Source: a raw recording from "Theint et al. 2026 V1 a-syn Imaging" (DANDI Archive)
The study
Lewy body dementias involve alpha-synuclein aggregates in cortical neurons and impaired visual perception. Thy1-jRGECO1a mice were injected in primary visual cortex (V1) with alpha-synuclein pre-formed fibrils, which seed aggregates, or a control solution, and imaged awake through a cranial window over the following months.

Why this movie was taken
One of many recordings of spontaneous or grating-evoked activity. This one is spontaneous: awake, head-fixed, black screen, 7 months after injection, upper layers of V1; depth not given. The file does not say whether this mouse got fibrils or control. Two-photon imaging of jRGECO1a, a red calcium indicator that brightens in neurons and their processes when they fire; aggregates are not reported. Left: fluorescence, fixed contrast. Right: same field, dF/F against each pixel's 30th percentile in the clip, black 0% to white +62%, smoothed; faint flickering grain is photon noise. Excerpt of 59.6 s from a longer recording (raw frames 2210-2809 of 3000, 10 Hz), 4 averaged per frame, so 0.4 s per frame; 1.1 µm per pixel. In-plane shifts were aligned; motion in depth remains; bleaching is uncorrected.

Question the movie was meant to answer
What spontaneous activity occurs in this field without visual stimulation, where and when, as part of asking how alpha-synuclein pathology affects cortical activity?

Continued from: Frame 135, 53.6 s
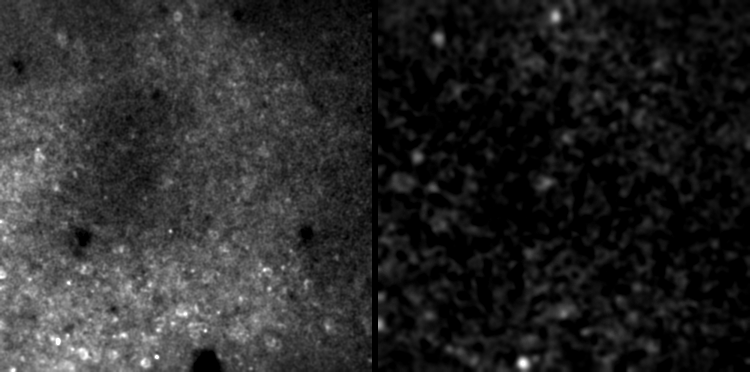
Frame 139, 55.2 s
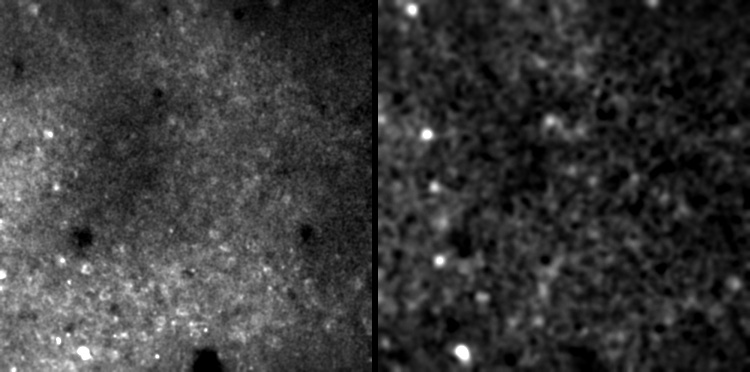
A field-wide calcium rise returns by 54.0 s and keeps building, while a lower-left neuron ramps up and several left-flank cells join it. The neuropil jumps from 3% to about 8% at 54.0 s, holds near 7% and reaches 10% by 55.2 s, which suggests sustained shared drive. The lower-margin neuron that climbed through 53.6 s has lost about half of its signal by 54.0 s, when another neuron just across the large vessel flares and then decays over two frames.

The lower-left neuron is moderately raised at 54.0-54.4 s and intense from 54.8 s. It stays visible in raw fluorescence throughout, so repeated spiking with calcium accumulation is likely. A soma near the upper-left corner builds from 54.8 s to a strong peak at 55.2 s, while a right-margin neuron flares for one frame only.

At 55.2 s compact spots appear along the left flank and beside the left vessel. Shared input could recruit them. The left-flank neuron lies at the site of the one active at 51.2 s, and a lower-left cell at the site active at 33.6 and 50.4 s, so parts of a recurring group may be returning, although I cannot confirm every cell. Some slow change in somatic detail begins here, so focus may contribute to the weaker spots.

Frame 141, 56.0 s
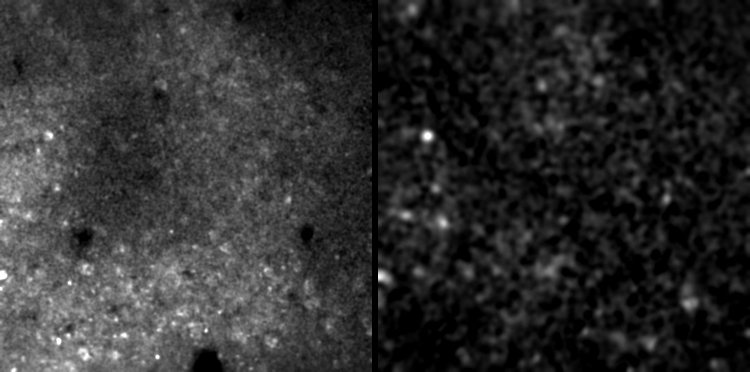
The shared calcium rise peaks and then halves, as activity broadens to the right side and narrows again. At 55.6 s the neuropil is about 12% up, nearly matching the strongest rise at 49.6 s, and more somata are active than at any earlier moment. A right-central pair and a lower-right neuron now brighten, while the lower-left neuron is still intense. Many cells joining a field-wide rise fits strong shared input.

By 56.0 s the neuropil has dropped to about 5% and the lower-left neuron is near baseline, a one-frame loss that ended spiking and fast clearance can explain; its ring shows again as it dims. The soma near the upper-left corner fades too. The pair's upper cell falls steeply while its lower partner lingers, much like the right-central pair at 50.0-50.4 s. The spot beside the upper dark hole returns as well. Somatic detail shifts somewhat during 55.2-56.0 s, but that shift is greatest at 56.0 s, when the rise has already fallen, so it does not drive the rise. The lower-right neuron's fading tail supports spiking.

One left-flank neuron stays bright throughout, so prolonged firing is likely. A left-margin soma brightens at 56.0 s against falling neuropil, suggesting selective firing.

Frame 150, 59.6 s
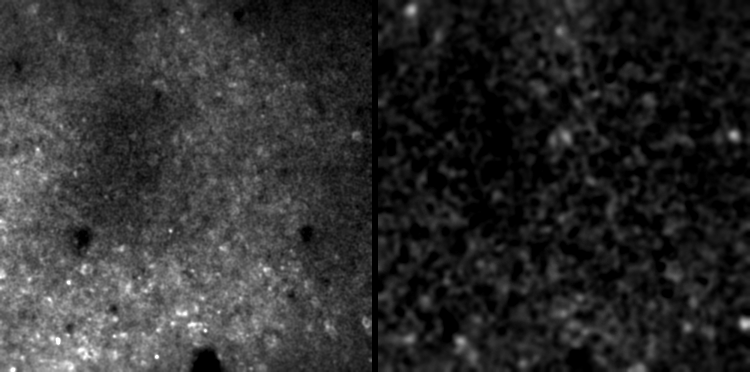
V1 ends the excerpt in sparse, staggered firing on either side of another lull. A further field-wide rise comes at 56.4 s, about 8%, with one upper-margin neuron flaring. By 56.8 s the left-flank neuron has fallen to baseline and the left-margin soma has dimmed, while the lower-left neuron, at the same site that fired at 55.2 s, is intense again against dimmer neuropil. It has lost most of that signal by 57.2 s, when a neighbour already raised at 56.8 s peaks, so the two are probably recruited separately. The first cell's weaker returns at 58.4-59.2 s fit repeated firing.

Neuropil is lowest at 57.6-58.0 s, yet a right-sided neuron and a lower-margin one stand out, so a few cells can be active without strong shared drive. At 58.8-59.2 s a neuron at the lower right edge, at the site active at 23.2-24.0 s, is the strongest in the field and bright in raw fluorescence too; the upper-left corner soma peaks at 59.2 s. Both are dimmer but still visible at 59.6 s, consistent with calcium clearance. The right-sided neuron from 57.6 s, also raised at 58.8 s, then returns, beside a weak central pair.

Across the excerpt, changing sets of neurons carry the activity, several sites fire more than once, and field-wide rises recur that depth motion does not explain well. No effect of alpha-synuclein can be inferred.

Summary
Pyramidal neurons in upper-layer V1 report firing through jRGECO1a: spikes admit calcium, the indicator brightens, and the signal fades as calcium is cleared, with a half-decay of 110-180 ms in other Thy1-jRGECO1a mice (PMC6181368). Neuropil pools calcium from many dendrites and axons, so it reflects shared drive more than any single cell. Over 59.6 s, changing sets of neurons carried sparse, staggered activity: a flank pair at 0.0 s, a cell by the large vessel at 11.6 s, lower-right and lower-margin cells at 23.2-24.0 s, and a right-central cell at 44.4 s. Several sites fired repeatedly, notably a lower-left one (6.4, 8.4, 48.8, 55.2, 56.8 s). Neuropil was lowest at 18.8, 20.8 and 3.2 s. Field-wide rises of 7-12% recurred (1.2, 6.4, 16.4, 49.6, 55.6 s), and calcium stayed raised for much of 33.6-40.0 s. The focal plane drifted slowly from 23 s, with brief shifts at 0.4-1.2, 42.8 and 46.4 s.

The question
Partly answered. Without visual stimulation, scattered somata fire sparsely while the neuropil of the whole field rises and falls nearly together (correlation between quarters of the field 0.78-0.91), as reported for mouse V1 over at least 200 µm (PMC5519560). Most rises are probably real shared activity: they do not track changes in somatic detail that mark focal shifts, stable bright puncta do not brighten with them, and more somata are active during them (correlation about 0.5). One-frame collapses, as at 16.8 s, are compatible with this fast indicator. What drives the rises is unknown, because running, whisking and pupil are not recorded here. The effect of alpha-synuclein is not answered, because treatment is unknown, aggregates are invisible and there is no comparison with known treatment.

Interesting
1. Somata and neuropil are only partly coupled: cells shine over dim neuropil at 14.8, 32.0 and 48.8 s, whereas 29.6 s shows a diffuse rise with few bright somata. Local firing and shared input may vary separately. Moderate confidence; test with motion-corrected volumetric imaging alongside pupil and running records.

2. A lower-central and a lower-right neuron 130 µm apart rise together at 24.0, 42.0-42.4 and 48.8-49.2 s. Their correlation over the clip is 0.72, against at most 0.31 after time shifts, and 0.52 once drift and neuropil are removed. They could belong to an ensemble or share an input. Moderate confidence that they co-vary, low on why; test in the full recording, then by holographic stimulation of one cell.

3. A tiny lower-right spot ignores the neuropil rises and fades only as the focal plane drifts (correlation -0.95 with the drift), so it is a stable structure. In other work jRGECO1a accumulates in lysosomes as bright, unresponsive puncta (PMC4846379, PMC6181368); lipofuscin is an alternative. High confidence that it is not a spiking soma, low on its identity. Test with spectral imaging and LAMP1 staining, adding phospho-synuclein to check for any link with pathology.

